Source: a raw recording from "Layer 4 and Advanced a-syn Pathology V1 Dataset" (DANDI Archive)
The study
Alpha-synuclein preformed fibrils, which seed Lewy-like aggregates, were injected into mouse primary visual cortex (V1), and neuronal calcium was imaged there in vivo months later. Layer 4 was followed at 3-6 months in Scnn1a-Cre:GCaMP8s mice; Thy1-jRGECO1a mice served for advanced pathology.

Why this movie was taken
It is one of many runs collected to follow V1 activity; nobody chose it for what it shows. It is a spontaneous activity run in live mouse 1159, 5 months after injection; the file does not say whether this mouse got fibrils or was a control. Two-photon imaging shows GCaMP8s, targeted mainly to layer 4 excitatory neurons; it brightens when they fire and does not label aggregates. Left: fluorescence, fixed contrast. Right: same field, dF/F against each pixel's 30th percentile in this clip, 0% (black) to +78% (white); fine speckle is noise, embossed edges are tissue motion. Raw rate 10 Hz, 4 frames averaged, so 0.4 s per frame; 0-59.6 s is an excerpt (raw frames 1183-1782 of 3000). Frames were rigidly aligned and smoothed; bleaching is uncorrected. Scale not recorded; the view may be rotated or mirrored.

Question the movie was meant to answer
Which cells or regions, if any, change in calcium signal during this spontaneous run, when, and are changes isolated or shared across the field?

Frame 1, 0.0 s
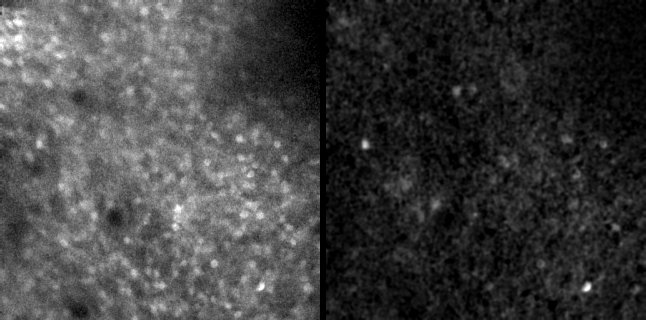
The tissue is primary visual cortex of a live mouse, where densely packed layer 4 excitatory neurons express GCaMP8s. These cells normally receive thalamic input, excite one another through recurrent synapses, are held in check by local inhibitory neurons, and pass activity mainly to layer 2/3. When a neuron spikes, voltage-gated channels admit calcium, which binds the sensor and brightens it; the signal outlasts the spikes, so each 0.4 s frame reports recent firing. With no stimulus driving them, the run asks whether neurons fire alone or together. Alpha-synuclein aggregates could disturb that balance, but this mouse's treatment is unknown and aggregates are unlabelled.

At this moment activity is sparse. Two compact, soma-sized spots, far apart, stand well above their own baselines, and a weaker neighbouring pair and a few faint cells are modestly raised. Most cells that look bright in raw fluorescence are near baseline in dF/F, so their brightness probably reflects expression or resting calcium rather than firing. A few diffuse patches may be neuropil, the mixed signal of dendrites and axons, or out-of-focus cells. The round dark gaps are probably vessels, and the dim corner is probably shadowed by a surface vessel or weakly labelled, so silence there is uninformative. One frame cannot show whether these transients are rising or decaying.

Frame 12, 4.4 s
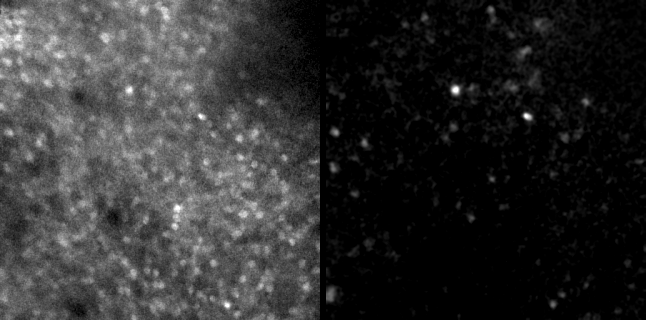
Individual layer 4 neurons are firing in turn rather than as one population. The two neurons active at the start are both decaying: the one near the bottom is nearly gone within about 2.5 s, the other fades more slowly, as expected if calcium is being pumped out without enough new spikes to replace it. Meanwhile a central neuron switches on by 0.8 s and then declines, and another beside the dim corner switches on by 2.4 s and stays bright. These abrupt onsets suggest short bursts. One member of the earlier weak pair instead climbs over several seconds, probably through repeated firing, while its neighbour stays weak, so proximity alone does not make them fire together.

A few cells near one edge brighten from about 2.4 s, a loose overlap at most. The background across the field flickers and is low now, possibly from neuropil or slight axial motion, so the simultaneous dimming of weaker cells need not mean shared silencing.

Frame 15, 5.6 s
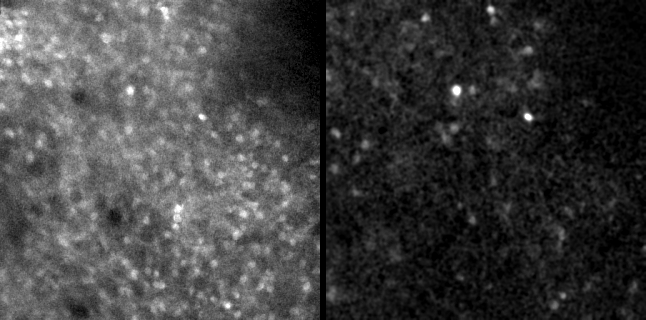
The two most active neurons keep their calcium high by renewed firing rather than by slow decay. The one beside the dim corner dips by about a quarter at 3.2 s, then climbs past its first level by 5.2-5.6 s, so new spiking is probably adding calcium faster than it is cleared. The climbing member of the weak pair dips at 4.8-5.2 s, then rebounds at 5.6 s, suggesting a pause and a renewed burst; its neighbour rises only modestly.

At 5.6 s the background lifts faintly across most of the field, between cells as well as in them, and a few cells near the top edge brighten somewhat more. The cells stay in place and in focus, so sideways motion is unlikely. The rise, about 9%, is nearly as large in the dim corner, where few labelled cells show, which fits a brief change in overall brightness at least as well as shared synaptic input to the neuropil. It also adds to the pair's apparent rebound. A population event is therefore not established; clear firing remains confined to a few scattered neurons.

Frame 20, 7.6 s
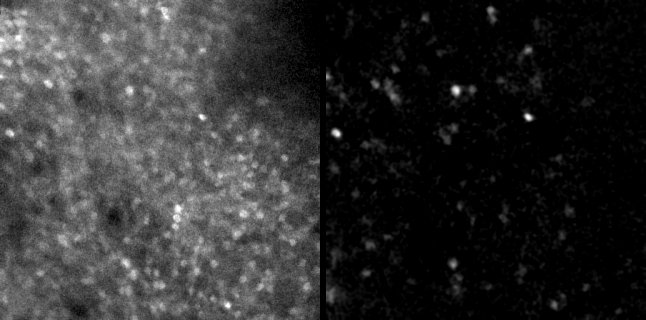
Activity passes to another neuron while the earlier leaders wind down. A cell at the field edge farthest from the dim corner, moderately raised since about 4 s, jumps between 6.8 and 7.2 s and then eases slightly. The jump suggests a sudden burst on top of lower-rate firing. The climbing pair member declines gradually as clearance overtakes new calcium entry, and its neighbour stays weak. The neuron beside the dim corner remains high, weakening slightly by 7.6 s.

Between the edge cell and the pair, a small cluster brightens from about 6.0 s into a patch, perhaps neighbouring cells sharing input, or dendrites and out-of-focus somata. A distant cell near the bottom switches on by 6.4 s and stays moderately bright.

The field-wide lift has largely gone by 6.0 s. That speed does not exclude neuropil calcium, because GCaMP8s fluorescence halves in about 0.2 s in fly visual neurons (PMC10060165). The pair member stays bright after the lift, so its rebound was largely real. Firing remains scattered and staggered.

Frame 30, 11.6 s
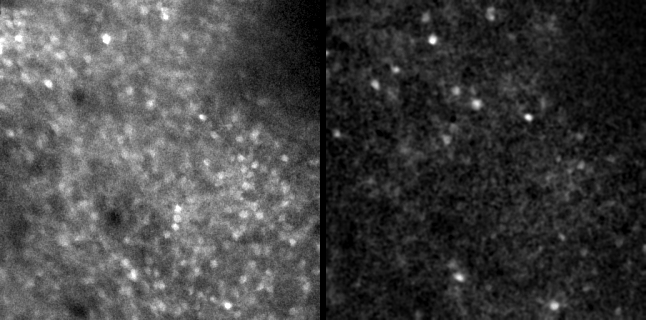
Two more layer 4 neurons are recruited at nearly the same time while the earlier leaders fade. One, toward the top edge, is only faintly raised at 10.8 s and strong by 11.6 s; the other, just beside the weak pair but distinct from its quiet member, emerges over the same 0.8 s. Such fast onsets suggest bursts. Near the bottom, a cell next to the one that switched on at 6.4 s is modestly raised by 9.6 s and stronger at 11.6 s.

The edge neuron decays steadily over about 4 s, as calcium clearance outpaces new spiking. The climbing pair member also weakens, with a small rise at 10.4 s. The neuron beside the dim corner is still high after 9 s, too long for one burst, so it is probably firing repeatedly.

These onsets coincide with a broad lift between cells at 11.6 s. Shared input is possible, but similar weaker lifts come and go, and axial motion could contribute, so two near-simultaneous cells do not establish a population event.

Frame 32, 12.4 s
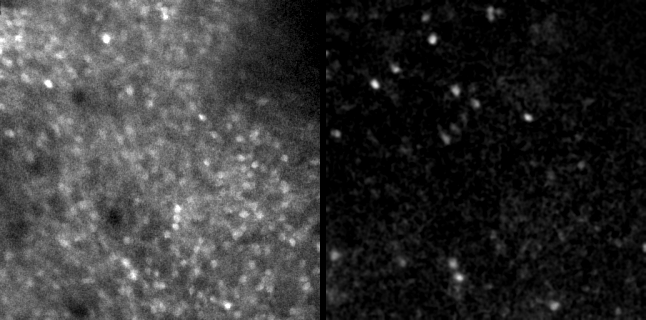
Layer 4 firing keeps shifting between individual neurons while the shared background falls away. A neuron in the upper field, on the side opposite the dim corner, is only moderately raised at 11.6 s, then becomes strong by 12.0 s and stays high, suggesting a new burst. The active neuron nearest the dim-corner cell drops sharply by 12.0 s; probably it stopped spiking and cleared its calcium, though losing the background contributes. The recently recruited neuron toward the top edge stays high, easing slightly by 12.4 s.

Near the bottom, one neuron of an adjacent pair strengthens beside its already active neighbour, a local overlap that could reflect shared input. A weak signal also appears at the lower edge opposite the dim corner.

The lift between cells fades over 0.4-0.8 s, and the dim corner falls by a similar fraction. GCaMP8s could follow neuropil calcium that quickly, but an equal change where few labelled cells show also fits a shift in overall brightness.

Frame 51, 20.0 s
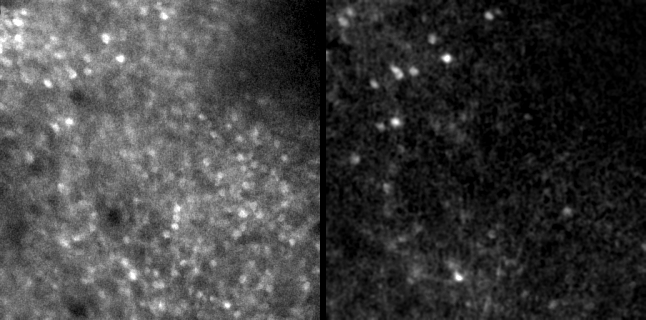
Layer 4 activity hands over to a new group of neurons in the upper field, on the side away from the dim corner. The two leaders there at 12.4 s stay high until about 16 s, then decline as calcium clearance overtakes spiking. The neuron beside the dim corner also winds down and is near baseline by 17.6 s. In the bottom pair, one member fades by about 14.8 s while its partner remains bright throughout, so they share a location but not a sustained drive. A top-edge neuron brightens at 14.8 s, dips at 16.0 s and rebounds by 17.2 s, suggesting separate bursts.

By 20.0 s two upper-field neurons are strong. Both had already risen moderately at 18.0 s and sagged by 18.8 s, so they rise together twice, and several nearby cells rise with them. This is the clearest local overlap so far and could reflect shared recurrent or thalamic input. A diffuse lift accompanies it, mainly on that side and below, perhaps neuropil activity, but fine streaking suggests motion contributes. A field-wide population event is still not established.

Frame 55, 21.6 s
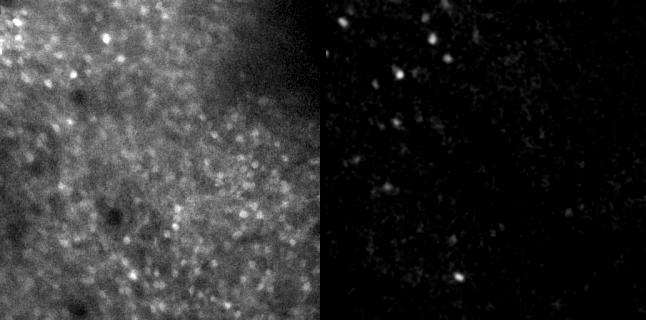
The upper-field neurons now fire as a loose, staggered group, which strengthens the case for local overlap. The two leaders at 20.0 s stay high through about 20.8 s and then decline as clearance overtakes spiking. Within 0.4 s of their peak, three others join: one near the vessel gap, one closer to the top edge and one at the far top corner all jump from weak or moderate to strong by 20.4 s. The first of these outlasts the leaders and is still strong at 21.6 s. It carries a short extension that could be a dendrite or a neighbouring cell. Shared recurrent or thalamic drive could link them, but one episode cannot exclude coincidence.

The remaining bottom-pair neuron stays bright on its own schedule, and most of the opposite side shows little somatic response.

The diffuse lift peaks at 20.4 s, then falls sharply by 21.6 s across nearly the whole field. Neuropil decay or axial motion could explain this, so it exaggerates the dimming of weaker cells.

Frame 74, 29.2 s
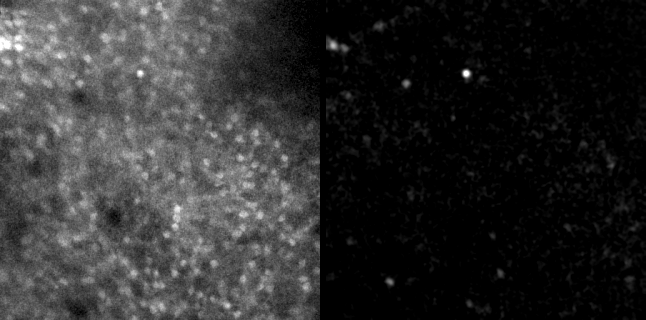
The loose upper-field group falls quiet, and layer 4 activity restarts in different neurons. Its members are weak by 22.8 s and near baseline by 24.0 s; the long-active bottom neuron follows by about 24.4 s. Calcium clearance now outpaces spiking in both places, and motion streaks at 22.8 s may exaggerate the drop.

By 25.6 s a neuron between that group and the dim corner switches on. It is strong by 26.8 s and still bright at 29.2 s, probably through repeated spiking. A weaker cell beside the vessel gap holds a moderate signal over the same period, while two adjacent cells at the far edge strengthen gradually.

At 26.8 s two bottom neurons are strong but have lost about half their signal by 28.0 s, suggesting short bursts. They coincide with an even, field-wide lift of about 6%. The dim corner and vessel gaps tend to follow such lifts by a similar fraction, so a change in overall brightness is at least as plausible as neuropil input. It is far too small to explain the two neurons, whose near-simultaneous rise could reflect a shared input. Few somata respond strongly.

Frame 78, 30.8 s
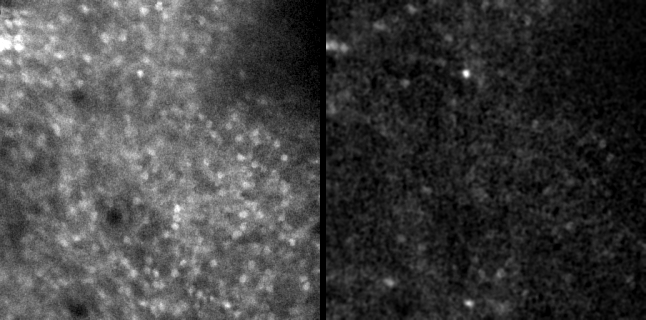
Most layer 4 neurons stay quiet while the current leaders wind down, until a broad lift arrives in the last 0.4 s. The neuron between the upper-field group and the dim corner eases by roughly a quarter but remains strong, so it is probably still spiking often enough to offset much of its calcium clearance. The cell beside the vessel gap fades by 30.0 s, and the two far-edge cells weaken gradually, consistent with clearance overtaking their firing. On the opposite side, one cell brightens only at 29.6 s and then fades, probably a small burst.

At 30.8 s one of the two bottom neurons that burst at 26.8 s fires again, and the other begins to rise, as signal increases between cells across most of the field. Their reunion hints at a common input. The lift is even, with little streaking. It reaches about 10% in the dim corner as well as elsewhere, which favours a change in overall brightness over neuropil firing, though axial motion or out-of-focus light remains possible. It also inflates the far-edge cells' apparent recovery, but not the bottom neuron's rise, which is several times larger.

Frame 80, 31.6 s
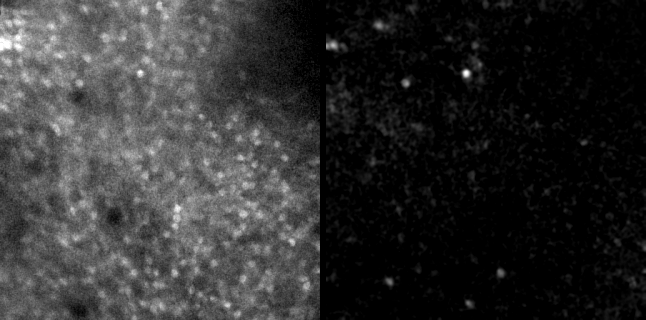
A few layer 4 neurons fire just as the shared lift collapses, so their signals cannot be explained by the lift. The cell beside the vessel gap, which had faded by 30.0 s, brightens again at 31.2 s and holds at 31.6 s, suggesting a new burst. Above the bottom edge, the partner of the bottom neuron peaks at 31.2 s, so the two that burst together at 26.8 s are again active together, then both ease. A top-edge cell stays raised through 31.6 s as the background falls. The long-active upper neuron remains strong, probably through repeated spiking.

The signal between cells falls in two steps over 0.8 s. The dim corner falls in the same two steps and by a similar fraction, so a change in overall brightness explains the drop at least as well as calcium clearing from neuropil. Shared input could have helped trigger the recurring bottom pair, though two episodes cannot show it, and most somata stay quiet.

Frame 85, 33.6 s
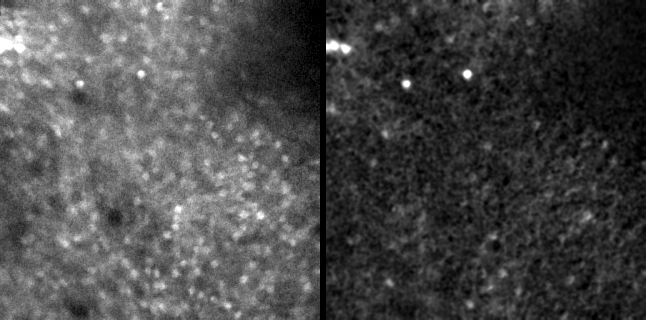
Several upper-field layer 4 neurons build or renew their firing, and their peaks converge as another broad lift arrives. The cell beside the vessel gap strengthens from 31.6 to 32.4 s and stays strong, so the burst suggested earlier probably continued as repeated spiking while the field was quiet. The long-active upper neuron eases by 33.2 s, then rebounds at 33.6 s. The two far-edge cells, weak at 32.8 s, begin rising at 33.2 s, the inner one most clearly, and both jump by 33.6 s. Their start precedes the lift, and their jump far exceeds it, so new spiking is likely. The top-edge cell and the neuron above the bottom edge fade.

Convergence of cells already active strengthens the case for shared excitatory input, perhaps with neuropil activity. However, the lift appears within 0.4 s with fine embossing opposite the far-edge cells, so motion probably contributes, and most somata still lack strong responses.

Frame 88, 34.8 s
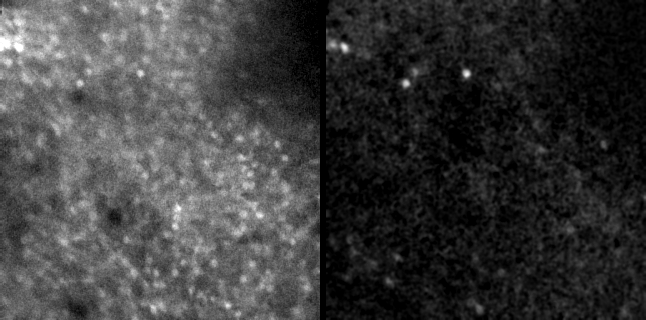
The converging upper-field neurons now wind down together, as calcium clearance overtakes spiking. All four stay strong through 34.0 s, and the two far-edge cells shrink back by 34.4 s. By 34.8 s the outer one is weak while the inner one remains fairly bright, so they rose together but lose calcium at different rates, probably because their spiking differed. The cell beside the vessel gap and the long-active neuron hold until 34.4 s, then weaken. This similar timing fits the end of a shared drive, though clipping hides earlier decline.

A previously quiet neighbour of the vessel-gap cell brightens faintly at 34.8 s against the falling background, suggesting a small new burst. Elsewhere, a bottom neuron rises briefly at 34.0 s and is nearly gone by 34.8 s.

The lift between cells persists at 34.0 s, then collapses by 34.8 s. Streaks below the dim corner show that motion contributes, so the drop, possibly partly axial, exaggerates the common fading.

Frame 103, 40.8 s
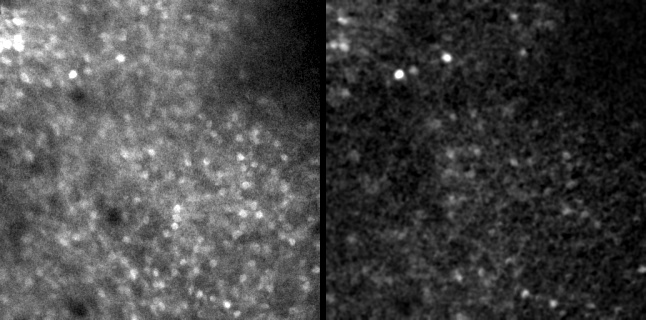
Layer 4 passes through a quiet spell, then re-engages two upper-field neurons that fired together around 20 s. The neighbour of the vessel-gap cell, faint at 34.8 s, peaks at 35.2-35.6 s while that cell and the long-active neuron fade, confirming a separate burst. It settles to a moderate level by 37.6 s, when most somata and the signal between them are near or below baseline. The dim corner sinks too, so lower overall brightness as well as ebbing input may contribute.

At 38.4 s the neighbour peaks again as two leaders of the earlier group and the bottom neuron that had accompanied it all jump within about 0.4 s. The leaders sag by 39.2 s, then are strong by 40.8 s as the neighbour weakens. The return of the same neurons suggests a common input or mutual connections. Another bottom neuron, active since 35.6 s, eases as two nearby cells rise.

The signal between cells rises briefly at 38.0-38.4 s, falls by 39.6 s and steps up again from 40.0 s, with several central somata modestly brighter by 40.8 s. Overall brightness, small tissue shifts and growing synaptic drive could all contribute. Strong firing remains sparse.

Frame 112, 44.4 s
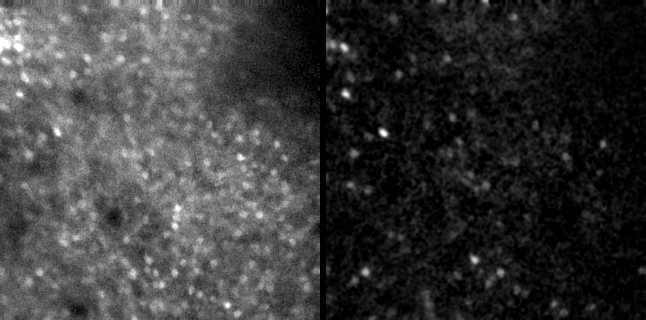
Layer 4 reaches its broadest recruitment so far as activity spreads from the two upper-field leaders to neurons on the side away from the dim corner and in the lower field. The leaders stay strong until about 43.6 s, then fade within roughly 1 s as calcium clearance overtakes spiking. Meanwhile a neuron near the far edge builds from moderate at 42.0 s to strong by 43.2 s, and another farther down goes from weak to strong over the same period; both remain active at 44.4 s, probably through repeated spiking.

Lower-field cells fire in sequence: one peaks briefly at 41.6 s, a second at 42.4 s, and a third is strong by 43.2 s. At 43.2-43.6 s about a dozen cells across these groups are active at once. This overlap suggests shared drive, but staggered onsets argue against one synchronous burst.

The signal between cells peaks at 43.6 s, rising about 11% in the dim corner and up to about 23% elsewhere, with a diffuse central patch. The unevenness suggests that neuropil or out-of-focus cells add to any change in overall brightness, though motion also shapes it. Background drops sharply at 44.4 s, exaggerating weaker cells' dimming, while the strongest somata persist.

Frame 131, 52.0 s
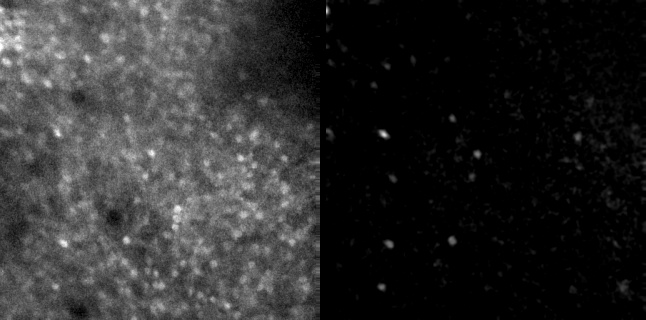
Layer 4 firing thins out, and one neuron pauses and then reactivates largely on its own. Of the two neurons on the side away from the dim corner, the one nearer the edge fades by 45.6 s. The one farther down declines to weak by 48.0 s, recovers by 49.6 s and stays active through 52.0 s, so it probably stopped spiking, cleared calcium, then began a second bout. Diagonal streaking at 48.0 s may deepen that dip, but the decline had already begun.

Another cell on that side is strong only around 45.6 s, a likely short burst. A central neuron, faint at 48.0 s, builds by 51.2 s and then eases. Two lower-field neurons are moderately active at 46.8 s and weaken by 50.8 s. One recovers by 51.2-51.6 s and is easing again at 52.0 s, when the other only begins to rise, so their second bouts are staggered and give little support for one shared input.

At 52.0 s the signal between cells drops almost everywhere except below the dim corner. The uneven drop could be ebbing neuropil activity or an axial shift; either way, the cell that brightens against it is probably firing.

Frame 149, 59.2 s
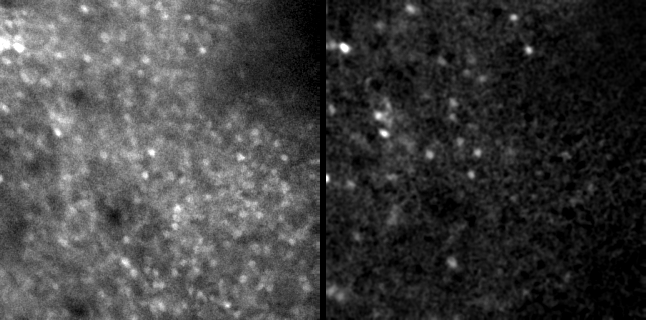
A staggered set of layer 4 neurons fires across the upper and central field, and several strengthen together before the background collapses. The reactivated neuron on the side away from the dim corner remains strong, probably through repeated spiking. Of two neighbouring central neurons, one switches on by 52.8 s and stays high; the other is moderate then, weak at 54.4 s and strong by 55.6 s. A top-edge neuron, already strong at 53.6 s, and a far-corner neuron dip and rise again over the same 0.8 s. This nearly shared strengthening could reflect common drive, although their first onsets differ. All five stay bright at 56.8 s although the signal between cells has collapsed, so neither the background lift nor the motion blur at 56.0-56.4 s explains them.

At 57.6 s, against a still-dark background, the neuron bordering the dim corner, the long-active neuron's neighbour, an edge cell and a lower-field cell all rise within 0.4 s, the clearest near-synchronous onset free of a lift. By 59.2 s the central pair and top-edge cell have weakened as clearance overtakes spiking, and the neighbour climbs further within a diffuse patch, possibly dendrites or out-of-focus cells. The two lower-field neurons active around 52.0-52.4 s have faded. A late lift could be neuropil activity, motion or overall brightness. Firing remains mostly sparse and staggered, with occasional local overlap.

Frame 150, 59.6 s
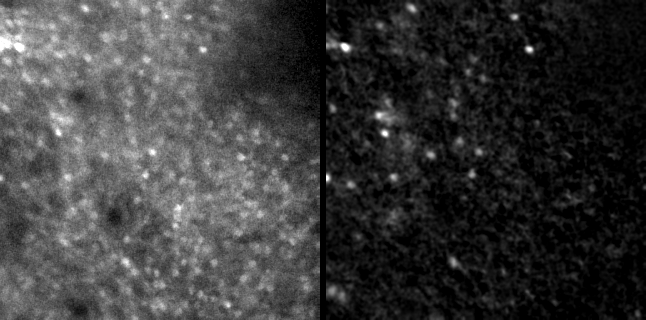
Layer 4 ends the excerpt with the same scattered neurons active and perhaps one new recruit. Below the long-active neuron and its neighbour, a cell that was only a faint smear at 59.2 s becomes a compact, moderate spot, brighter in fluorescence too. It rises while the signal between cells falls, so a small burst is more likely than the shared lift, but with no later frame a brief focus shift remains possible. A top-edge cell that has been building over the last 2 s also keeps brightening, probably through accumulating spikes.

The neuron bordering the dim corner stays strong, probably through continued spiking or slow sensor decay. The long-active neuron and its neighbour ease only slightly. The patch around the neighbour changes shape without clearly gaining signal, so motion could explain that. One of the central pair and the lower-field cell weaken slightly, no more than the falling background could account for, while the other central neuron holds.

The late lift falls by roughly a third within 0.4 s in most of the field but hardly in the dim corner. Weak neuropil decay, axial motion or uneven brightness could do this. The persistence of the strongest somata supports individual, staggered firing rather than a population event.

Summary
Layer 4 excitatory neurons in V1 receive thalamic input and excite one another, while local inhibition limits how many fire. Spiking admits calcium that brightens GCaMP8s; the signal fades when clearance outpaces new spikes. Over 59.6 s, activity passed among scattered neurons while most stayed near baseline. Two distant cells were active at 0.0 s. A neuron beside the dim corner then stayed bright from 2.4 s for over 9 s, probably through repeated spiking. Several separated cells were strong by 11.6 s. A loose group near a vessel gap overlapped at 20.0-21.6 s, and a different set converged at 33.6-34.0 s. After a quiet spell around 37.6 s, two leaders of the first group returned together at 38.4 s and were strong by 40.8 s. Recruitment was broadest at 43.2-43.6 s, when about a dozen cells were active at once. Staggered activity continued to the end, with four cells rising within 0.4 s at 57.6 s. Signal between cells rose and fell repeatedly, often by a similar fraction in the dim corner, so overall brightness changes probably add to neuropil activity and motion.

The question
The movie answers this partly. It clearly shows individual neurons changing at different times: compact transients occupy different sets of cells at 0.0, 11.6, 30.8, 40.8 and 59.6 s. Overlap occurs at 20.0-21.6, 33.6-34.0 and 43.2-43.6 s, but staggered onsets and few episodes leave shared drive unproven. Field-wide lifts, notably at 26.8 and 30.8 s, recruit few strong somata and appear about equally in the dim corner, so they are weak evidence for population firing. At 56.8 s five neurons stay bright after the background collapses, so their firing is not explained by it. Lack of somatic signal in the dim corner is uninformative. With treatment unknown and aggregates unlabelled, nothing here can be attributed to alpha-synuclein.

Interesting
1. Some signals last many seconds, as in the neuron beside the dim corner (2.4 to beyond 11.6 s), which dips and climbs again early on. Repeated spiking is likely, but slow calcium clearance could help. Confidence is high in the persistence, moderate in the cause. Cell-attached recording during imaging would separate them.

2. Some neurons fire in separate bouts: two bottom neurons around 26.8, 30.8-31.2 and 34.0 s, each with a field-wide lift too small to explain them, and another neuron before and after its 48.0 s dip. This could reflect fluctuating cortical state, recurring input or bursts that accompany movement. Confidence is moderate, as motion may deepen dips. Motion-corrected traces from all 3000 raw frames, with pupil, running and laser-power records, would test it.

3. The same two upper-field neurons, one beside the vessel gap, rise together at 18-21 s and again at 38-44 s; their traces correlate at 0.89 after local background is subtracted, although adjacent cells need not join. In layer 2/3 of mouse visual cortex, coactive ensembles also occur spontaneously and some are preserved for weeks (PMC8376248). A shared input or mutual connection could link this pair, but it was picked after the fact from two episodes. Confidence is high in the recurrence, low in the cause. The rest of the recording, then paired recordings or targeted photostimulation, would test it.

